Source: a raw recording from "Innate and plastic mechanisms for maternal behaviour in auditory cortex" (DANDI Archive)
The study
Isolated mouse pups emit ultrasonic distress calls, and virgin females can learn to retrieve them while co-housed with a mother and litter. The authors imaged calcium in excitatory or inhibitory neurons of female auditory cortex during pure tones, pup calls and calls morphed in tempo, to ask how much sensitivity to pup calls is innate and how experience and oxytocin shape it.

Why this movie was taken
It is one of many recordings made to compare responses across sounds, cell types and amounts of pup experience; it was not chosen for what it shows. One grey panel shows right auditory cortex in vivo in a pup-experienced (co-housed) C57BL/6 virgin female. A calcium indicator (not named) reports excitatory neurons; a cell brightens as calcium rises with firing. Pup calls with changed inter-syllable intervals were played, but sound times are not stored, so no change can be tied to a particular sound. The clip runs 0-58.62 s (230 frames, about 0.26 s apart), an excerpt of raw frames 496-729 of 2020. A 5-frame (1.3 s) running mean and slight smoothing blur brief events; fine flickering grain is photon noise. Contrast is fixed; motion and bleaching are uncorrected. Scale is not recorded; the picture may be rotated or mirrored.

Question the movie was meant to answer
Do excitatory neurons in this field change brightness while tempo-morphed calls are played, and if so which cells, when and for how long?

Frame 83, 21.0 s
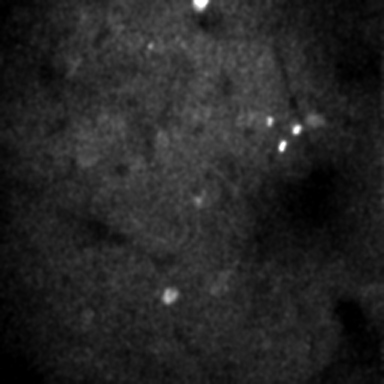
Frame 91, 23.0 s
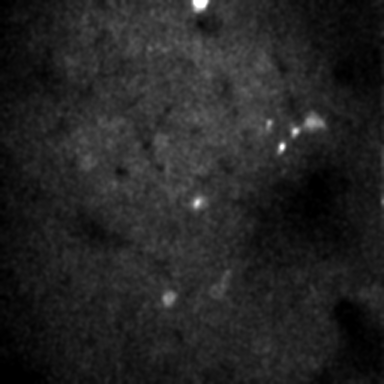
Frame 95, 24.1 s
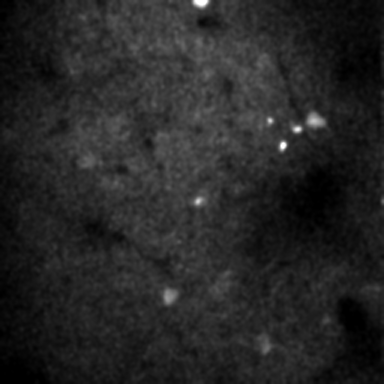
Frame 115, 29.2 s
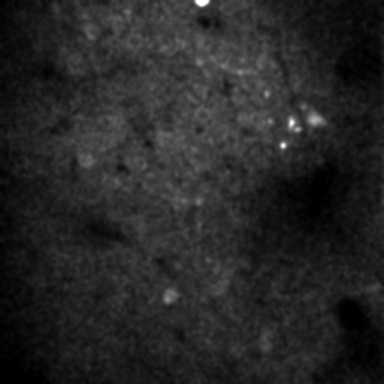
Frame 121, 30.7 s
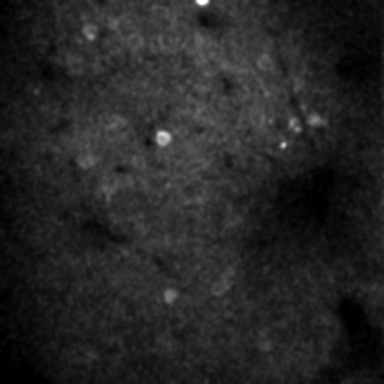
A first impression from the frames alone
Three separated small structures surge together twice, then fade in a fixed-looking order. All three are faint near 19.7 s and very bright by 20.5 s while the thin vessel and gaps stay sharp. They surge together again near 24.8 s. After about 26 s the one farthest from the pyramidal-shaped neuron fades first, and the lowest stays lit past 31 s. The lowest also sits at the same spot as a faint point in sheets from 0 s to the end, so it is a resident process whose calcium rises, not something that only drifts into view. Synchrony followed by unequal decay would suit branches of one dendritic tree with different calibre or clearance, or a dendritic calcium event spanning several branches. Shared parentage is inference. The brightest frames are clipped, so peak sizes cannot be compared, and tissue movement contaminates 21-24 s.

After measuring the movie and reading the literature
Three dots beside a neuron flash as one
In a mouse's hearing cortex, three tiny separate spots beside one nerve cell lit up together twice within one episode of about ten seconds, which fits branches of a single other cell crossing the picture, a known kind of event, although their shared origin could not be traced.

What cannot be tested comes first: no z-stack, no sparse label and no sound times exist for this clip, so shared parentage and any link to pup calls remain inference.

What is seen is one episode in which 3 of 3 compact spots beside a pyramidal-shaped neuron brighten in 2 of 2 surges, peaking near 21.8 and 25.1 s. Their correlations are 0.91-0.96, and no other separated pair among 33 dots reaches 0.85. Random triplets of the same shape score far lower. Two ways of measuring the rise disagree about order, so they are synchronous to about one frame and no leader can be named.

Processing did not make this. A five-frame mean blurs events, but a simulation shows that it preserves a lag between spots, and smoothing of about 1 px cannot join spots 21-29 px apart. Clipping hides true peaks. Excerpting matters more: 230 of 2,020 frames give one strong episode, so how often they fire together is unknown. Movement does not start the rise, and the dip persists at matched lateral displacement; focus may deepen it.

The adjacent soma is an unlikely parent: 3 of its 5 events pass with the spots near baseline; the other 2 overlap the episode. A neighbouring spot, D, also keeps its own schedule.

The second recording of the field gives no strong repeat. A dim joint rise at frame 83 beats random positions and displacement-matched frames, but 1 of 12 compact triplets of resident dots does as well, A rises equally alone at frame 140, and correlations outside it are near zero. It is suggestive only.

The fading order is partly upheld. The lowest spot is slowest in the early window (4.2 s against 2.4 and 2.6), but its interval overlaps B's over a longer window, B exceeds it later, and first-surge flux reverses A and B. Calibre, clearance, indicator saturation and continued firing were not separated.

My reading is one excitatory neuron other than the visible soma, its processes crossing the plane three times during two consecutive events: 70% for one parent, 55% for dendrite branches. Separate cells driven by the same sound are the main rival, about 20%.

The nearest opened paper finds sibling tuft branches in visual cortex correlated at 0.92; traced tuft dendrites in auditory cortex also typically act alike. What is left is one untraced example. The source paper could not be opened; its record mentions no dendrites.

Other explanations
1. One dendrite or axon crossing the plane three times: same synchrony, not excluded; about 15%, within the 70%.

2. Separate cells driven together by sound: about 20%. For: only one episode, sound times unknown. Against: shared double surge and dip limited to three neighbours, while D, E, F and P keep other schedules.

3. Focus or motion artefact as whole cause: under 5%. For: 2-3 px shift at frames 83-94. Against: rise starts before it; surge 2 comes when alignment has returned; the larger shift at frames 179-184 leaves the spots at 94/65/138. It may shape the dip.

4. Branches of P: under 5%, from 3 of 5 P events without them.

5. Unequal fade from unequal brightness, saturation or contamination: likely contributes; A is dimmest, C brightest, B contaminated by D.

6. Dim event in rec_15980496 as motion: frames 80-91 all lie at 4.4 px or more displacement. 18 displacement-matched frames elsewhere show no joint rise (mean z -0.42/0.15/-0.43 versus 2.17/2.77/3.85), which argues against lateral motion; focus is untested. Noise remains possible for A.

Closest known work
NEAREST, PMC6974354 (opened in passages): branches of one L5 apical tuft in awake mouse V1 correlate at mean r 0.92 (shuffled -0.04; 25 fields, 14 neurons), 3% of events branch-specific. Same: separate structures in one plane flashing together (r 0.91-0.96 here). Differs: sparse label, traced parentage, many events. Left as new: only one untraced example in densely labelled auditory cortex of a pup-experienced virgin, with a possible slower fade at one spot.

PMC9233502 (opened in passages): traced L2/3 tuft dendrites in mouse auditory cortex typically behave alike, correlation about 0.7, with occasional single-branch events. Same area; different task.

PMC11677229 (opened in passages): groups tuft pixels by covariance and warns that two correlated tufts may be merged, the same limit as here.

PMC4107854 (opened in passages): mainly Purkinje models; diameter alters calcium peaks and decay. Mechanism untested here.

PMC8979587 (abstract only): branch differences in calcium entry, L2/3 cells.

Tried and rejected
Connecting process or fourth member: none; weaker map peaks (0.65-0.77) are scattered grain. Parent P: rejected on 3 of 5 events. Fixed A-B-C fade order: not reproducible across windows or surges. A leading spot: the two methods disagree. A firm repeat in rec_15980496: whole-trace correlations weak (A-B 0.09, A-C 0.25, B-C 0.33); A and B have their maxima at other frames (140, 92); resident-dot triplets reach the score at any time in 0.4% of 20,000 draws, but 1 of 12 compact ones does. rec_15980486 shows a different field or depth. Groups of processes flashing together in rec_15981102 were seen, but that movie moves (sd 1.1-1.5 px) and parentage there is untested, so it is not counted.

